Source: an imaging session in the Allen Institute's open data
# A column of visual cortex keeps reporting change after the mouse stops answering

This mouse worked for two minutes. It was supposed to lick for water whenever a flashing picture was replaced by another. It collected ten drops, then all but stopped licking. For about eight more minutes it still braked on its running disc when the picture changed. Then that stopped too, and it simply ran, covering 1.9 km in the hour. On average, its primary visual cortex signalled changes about as strongly in all three phases.

The long, steady run also exposed the workings of the column. A thin band of cells answered each picture first. Just 40 µm below, cells behaved quite differently: most paused after the picture, and many then fired in the blank that followed, more strongly with each repeat. Meanwhile the set of cells representing each picture shifted over the hour, and could jump part of the way back in under a second.

## The circuit and the experiment

Primary visual cortex receives its main input from the thalamus in layer 4, which relays it to layers 2/3 and 5. Layer 2/3 cells fire sparsely, while layer 5 cells, a main output of the cortex, have the highest firing rates (Senzai et al., 2019, Neuron).

Here 3,915 neurons were imaged in a five-month-old female mouse, in eight stacked planes 400 µm wide, at nominal depths of 46 to 317 µm. Excitatory and inhibitory neurons alike carried a fast calcium indicator confined to the cell body, so the two classes cannot be told apart. Activity is given as a percentage of each cell's baseline fluorescence. A faint leak of screen light confirmed the stimulus timing to within about 10 ms and was subtracted.

The mouse was at the training stage that introduces natural images. One of eight images flashed for 250 ms, with 500 ms of grey between flashes, and repeated until another took its place. There were 353 such changes. All measurements below come from this one session, and the mechanisms offered are interpretations.

## The change signal outlasts licking and braking

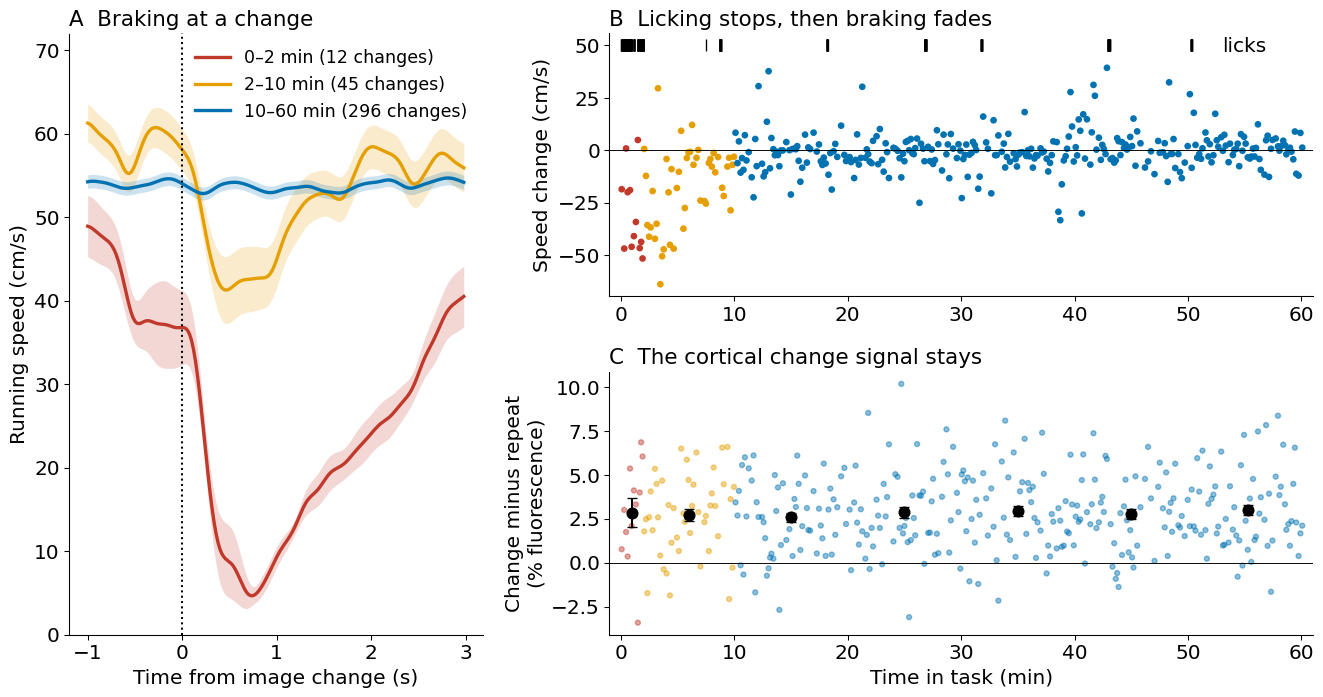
In the first two minutes the mouse licked after 11 of 12 changes, five of which came with free water. It licked after only two of the remaining 341, although licks that missed the spout would have gone unrecorded. Yet for a while it plainly still saw the changes. Between minutes 2 and 5 it licked at none of 18 but slowed by an average of 28 cm/s, almost the 30 cm/s it had shed while working. Braking was half complete 260 ms after the new image appeared, whereas repeated images drew only a brief hesitation of about 8 cm/s. The drop at changes shrank to 10 cm/s in minutes 5 to 10 and to 0.4 cm/s thereafter. Over the hour the mouse was running 98% of the time, at a median of 56 cm/s.

The cortex did not follow this decline. Averaged over all cells, a new image evoked more activity than its own fourth and fifth flashes. The excess was 2.9 ± 0.8% of baseline while the mouse licked, 2.7 ± 0.3% while it only braked, and 2.8 ± 0.1% when it did neither (means and standard errors). About a quarter of the last figure was activity carried over from the preceding blank. During the braking phase, a larger signal did not predict harder braking.

The signal was widely shared. In the last 50 minutes, 24% of cells responded significantly more to changes than to repeats, and 1% responded less. Cells that no repeated image excited supplied a fifth of the total. The absolute excess was similar from top to bottom of the column, so it stood out most where repeats evoked least. A change drew 2.8 times the repeat response at 46 and 85 µm, but only 1.3 to 1.4 times at 240 µm and below. By the second flash the excess was gone.

Stimulus-specific adaptation is the likely mechanism: recently used inputs weaken, and a new image arrives through fresh ones. A model with depressing synapses accounts for neural responses and behaviour in this task (Hu et al., 2021, PLoS Computational Biology), and such a process needs no motivation. The failure to respond therefore probably arose downstream of this cortex. With only twelve changes in the working phase, however, a modest boost from engagement could have been missed.

## A fast band at 200 µm leads the column

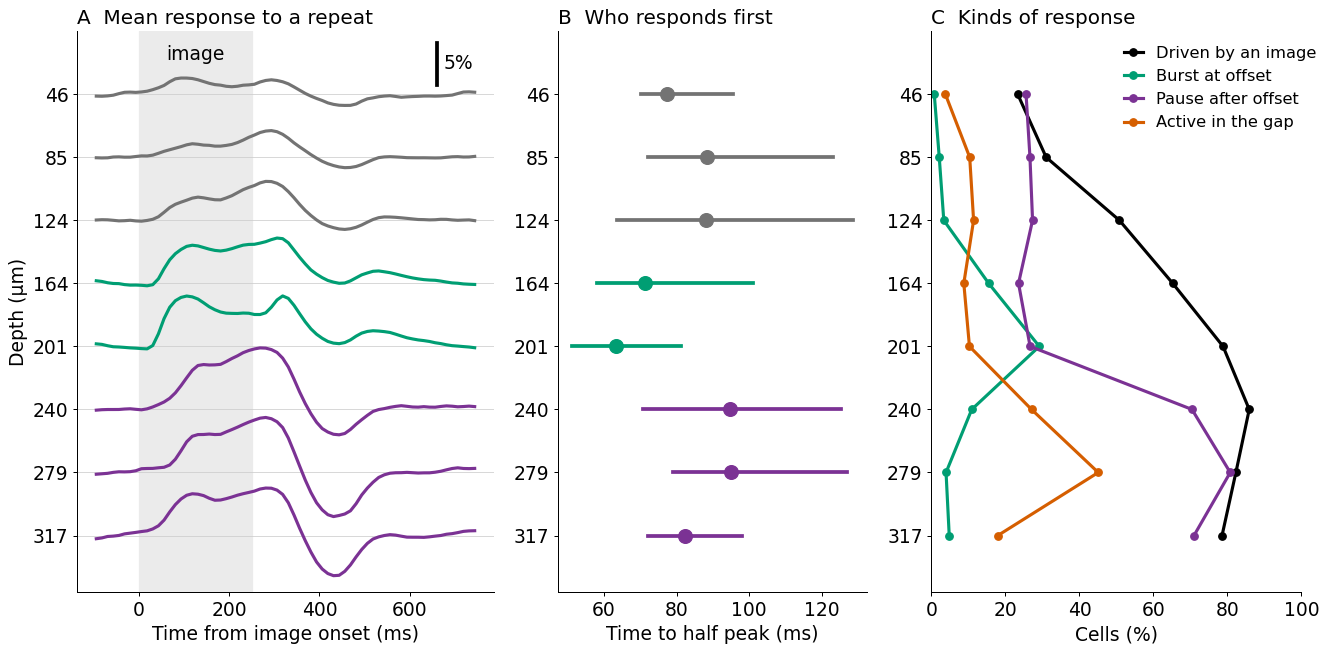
Repeated images excited 65% of cells, meaning a reliable rise of at least 5% to one or more images. The typical excited cell answered two of the eight. The proportion climbed from 23% at 46 µm and 31% at 85 µm to between 79 and 86% from 201 µm down. Many of the rest were selective rather than unresponsive, since 55% of them responded reproducibly to a film shown after the task.

Activity began in the middle of the stack. Among well-driven cells, the median time to half of the peak response was 63 ms at 201 µm and 71 ms at 164 µm. Cells at 85 and 124 µm followed at 88 ms, and those at 240 and 279 µm at 95 ms. The deepest cells, at 317 µm, were earlier again, at 82 ms, as were the few driven cells at 46 µm. The 201 µm plane led for all eight images, and kept its lead among responses of similar size. The bars in the middle panel span the central half of the cells and show that the depths overlap. Each cell's timing was nonetheless dependable, differing by a median of 6 ms between separate halves of the trials.

The same band marked the end of an image. At 201 µm, 29% of cells gave a sharp burst when some image vanished, reaching half height about 50 ms after offset. Only 2 to 3% did so at 85 and 124 µm, and 4 to 5% in the two deepest planes.

Prompt responses to both appearance and disappearance are what direct thalamic drive should produce, so this band is probably layer 4. That is an inference from function, and 200 µm is unusually shallow for layer 4. The depth labels may understate the true depth, or the cortex may be compressed under the window. Cell size does not single out the band, since cell bodies were about 10.5 µm across in every plane from 85 to 240 µm. They did widen to 12.5 µm at 317 µm, as expected if the stack ends in layer 5.

## Below the band, cells are more often suppressed and pause together

Images suppressed 26% of cells, meaning that activity during one or more images reliably fell at least 5% below its level just before the flash. Only 0.1% passed that test when flash times were scrambled. Suppression rose from 16% of cells in the top three planes to 37% in the bottom three. It was usually selective: about two thirds of suppressed cells were excited by some other image. Suppressed cells were twice as active as the rest on a plain grey screen, so they had more ongoing activity to lose, and nearly half were the gap cells described below, which fire between flashes. In 60% of cases the image took them below their grey-screen level.

A more widespread suppression came after the image had gone. About 190 ms after offset, mean activity in the three deep planes dropped 3 to 6% below its level before the flash, recovering within roughly 150 ms. The upper border of this pause was abrupt. It appeared in about a quarter of cells at every depth down to 201 µm, then in 70% at 240 µm, 81% at 279 µm and 71% at 317 µm. It followed all eight images, and it was present after the very first flash of a new one.

Brain movement is an unlikely cause, because upper planes scanned at the same instant dipped by only about 1%. The pause also survived full subtraction of the glow surrounding each cell. Measured against the activity on either side of it, it averaged 4% when the mouse ran faster than 60 cm/s and 1.9% below 25 cm/s. It did not require running, however: on 75 flashes when the mouse was nearly still, it was 2.9 ± 0.5%.

One guess is that the offset burst in the input band recruits inhibitory neurons, which briefly silence the continuously active cells beneath. The order of events fits. A momentary loss of thalamic drive would look much the same, however, and calcium signals cannot separate the two.

## Gap cells build up a trace of the repeated image

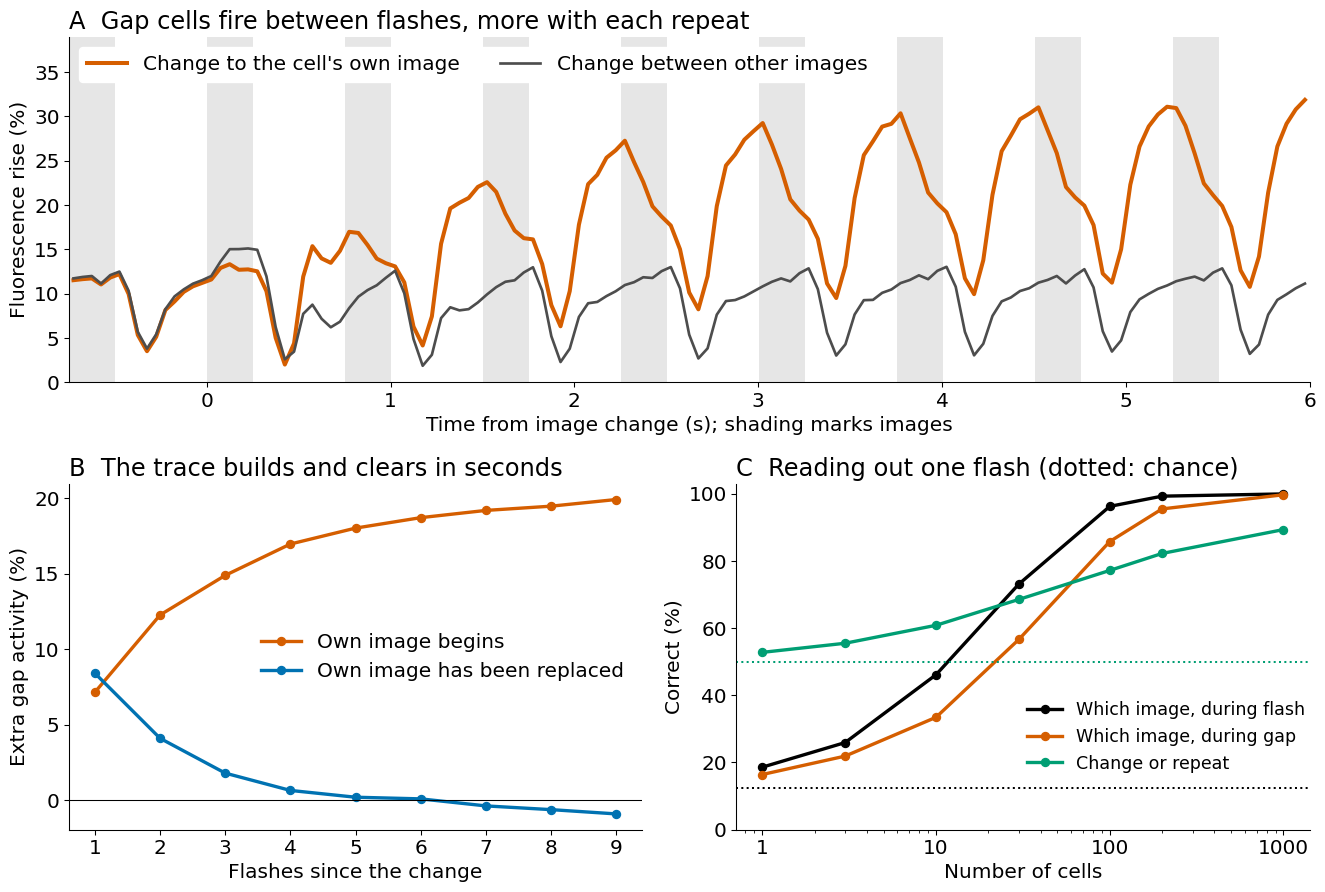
After the pause, some cells became active while the screen was blank, and only following particular images. There were 679 of these gap cells, 17% of the population, against 0.2% when image labels were shuffled. Nearly three quarters did this for just one image. They made up about 10% of cells between 85 and 201 µm, 27% at 240 µm, 45% at 279 µm and 18% at 317 µm.

Their activity was not the fading tail of a visual response. It rose from a trough about a quarter of a second after the image disappeared, stayed high until the next flash, and fell during that flash. On its first flash, before any trace had built up, a cell's own image excited it less on average than other images did.

The gap activity grew with repetition. Measured on trials not used to identify the cells, it exceeded the level following the same flash of other images by 7% of baseline after the first flash, 12% after the second, 18% after the fifth and 20% after the ninth. Once the image was replaced, the excess fell to 8% in the first gap and below 1% by the fourth. The trace was present during both slow and fast running, and was undiminished at the end of the hour.

Gap cells were identified on late repeats, which favours growth; cells picked for their activity in the first gap held steady instead. But growth was also visible without selecting any cells. In the three deep planes, the differences in gap activity from one image to another widened by about half over nine flashes, whereas in the top three they did not widen at all. Mean gap activity in the deep planes rose too, from 4.4% to 7.0%, though this was mostly a return to the grey-screen level after a general dip that followed a change.

So while the response to the image loses its excess within one flash, a second, mostly deep signal accumulates over several seconds. Delayed, stimulus-selective activity after a flash is known in mouse visual cortex (Funayama et al., 2015, PLoS Biology). Inhibitory VIP neurons also ramp up between familiar images in this task (Garrett et al., 2020, eLife), but they are too rare to make up nearly half of a plane.

The simplest guess is a neural afterimage. As the pathway adapts to a picture, uniform grey comes to act like that picture's negative and excites a different set of cells. That would explain the selectivity and the gradual growth, and it could begin as early as the retina. Anticipation of the next flash remains possible, since no flashes were omitted to test it. Whatever its origin, the trace persisted in an animal that was making no visible use of it.

## Identity takes a hundred cells to read; change takes far more

On a single flash, a weighted sum of randomly chosen cells identified which of the eight images was showing 47% of the time with 10 cells, 72% with 30, 96% with 100 and 99% with 200. These scores come from held-out trials, and chance is 12.5%. The large cells at 317 µm were the most informative, perhaps partly because their signals are cleaner: 30 of them scored 90%, against about 60 to 75% for 30 cells in any other plane. In the last 200 ms of the grey gap, 100 cells still named the preceding image 87% of the time, although lingering calcium contributes to that figure along with the gap cells.

Whether the image had just changed was harder to read from one flash. Against a chance level of 50%, 100 cells scored 76% and 1,000 scored 88%. The likely reason is that identity is carried by large differences between cells, whereas the change signal is a small shared lift that competes with shared fluctuations. Pooling more cells removes those only slowly. A reader with a memory would do better: comparing each pattern with the one before scored 87% with 100 cells and 97% with 1,000.

The same population carried the mouse's pace. Activity rose with speed in 15% of cells and fell in 12%, counting correlations stronger than 0.1. One hundred cells predicted 46% of the variance in speed and 1,000 predicted 77%, probably through the arousal and movement signals known to reach visual cortex.

## The image code drifts, and can jump part of the way back

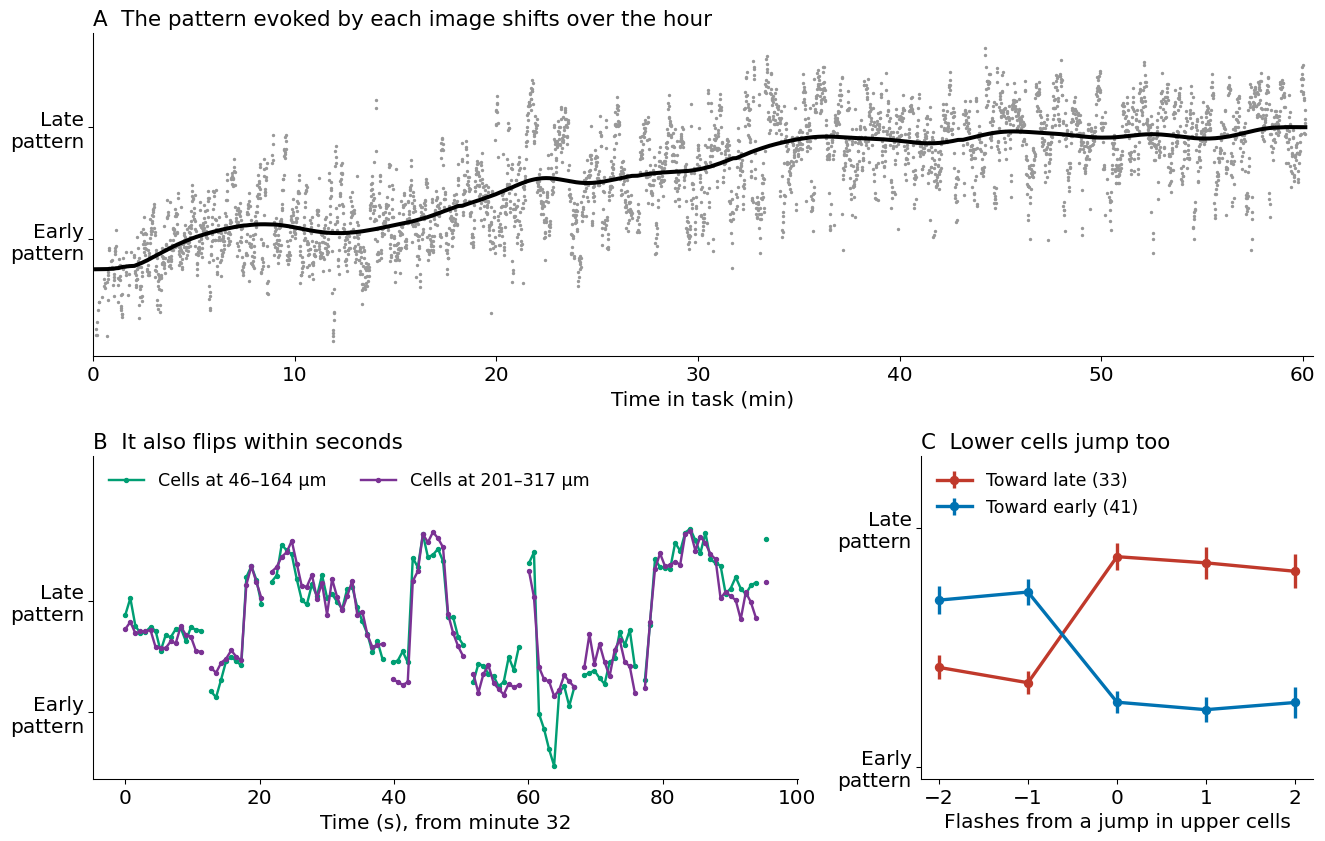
The cells that represented an image late in the hour were partly different from those that did so early. Population patterns for the same image correlated at 0.66 when less than five minutes apart and at 0.47 when more than 40 minutes apart; different images correlated at 0.14. Between the first and last 20 minutes, 28% of sizeable responses fell by more than half and 12% more than doubled. Only 47% of well-driven cells kept the same best image, compared with 75% between interleaved sets of trials. A readout of 100 cells trained early scored 77% late in the session, against 95% when trained late. With 1,000 cells it still scored 99%.

Fading explains only part of this. The mean response did decline by 28%, but among cells whose responses to several images changed, 48% gained one image while losing another. The focal plane ended within 1.5 µm of where it began, and comparing periods of matched running speed left the drift intact.

The surprise is how quickly the pattern could move. Each flash can be placed on a scale running from that image's early pattern to its late pattern; the lower left panel shows a stretch chosen for its clear swings. On 74 occasions, with the image unchanged, cells in the upper four planes jumped more than 60% of that distance from one flash to the next. Of these jumps, 41 went toward the early pattern. Every time, the separate cells of the lower four planes moved the same way on the same flash, on average by half the distance, and they typically stayed there for the following flashes. The state also tended to carry over when the image changed (correlation 0.40). Most jumps brought a brief lift in mean activity, on average about 2.6% of baseline, much like a real image change.

The jumps did not restore the early code. Most of what changed in a jump lay off the early-to-late scale: cell by cell, jumps and the hour's drift correlated at only about 0.3, even allowing for noise. Late in the session, a backward jump left the lower cells midway, resembling the early and late patterns equally.

Slow synaptic rewiring cannot move a whole column back and forth in steps of 750 ms. A shared input can, and the best guess is eye position. A quick eye movement would slide the picture across the receptive fields, exchange one set of responding cells for another and engage unadapted inputs, mimicking a change. A slow creep in resting gaze could then contribute to the drift. No eye measurements were available, and jumps were somewhat commoner when the mouse was slow or changing pace, so shifts in pupil size or arousal remain candidates. Behavioural state is known to contribute to apparent drift in visual cortex (Sadeh and Clopath, 2022, eLife). In this mouse, patterns that also came and went within seconds accounted for a quarter to a half of the hour's drift. The rest could reflect slower changes of state or true plasticity.

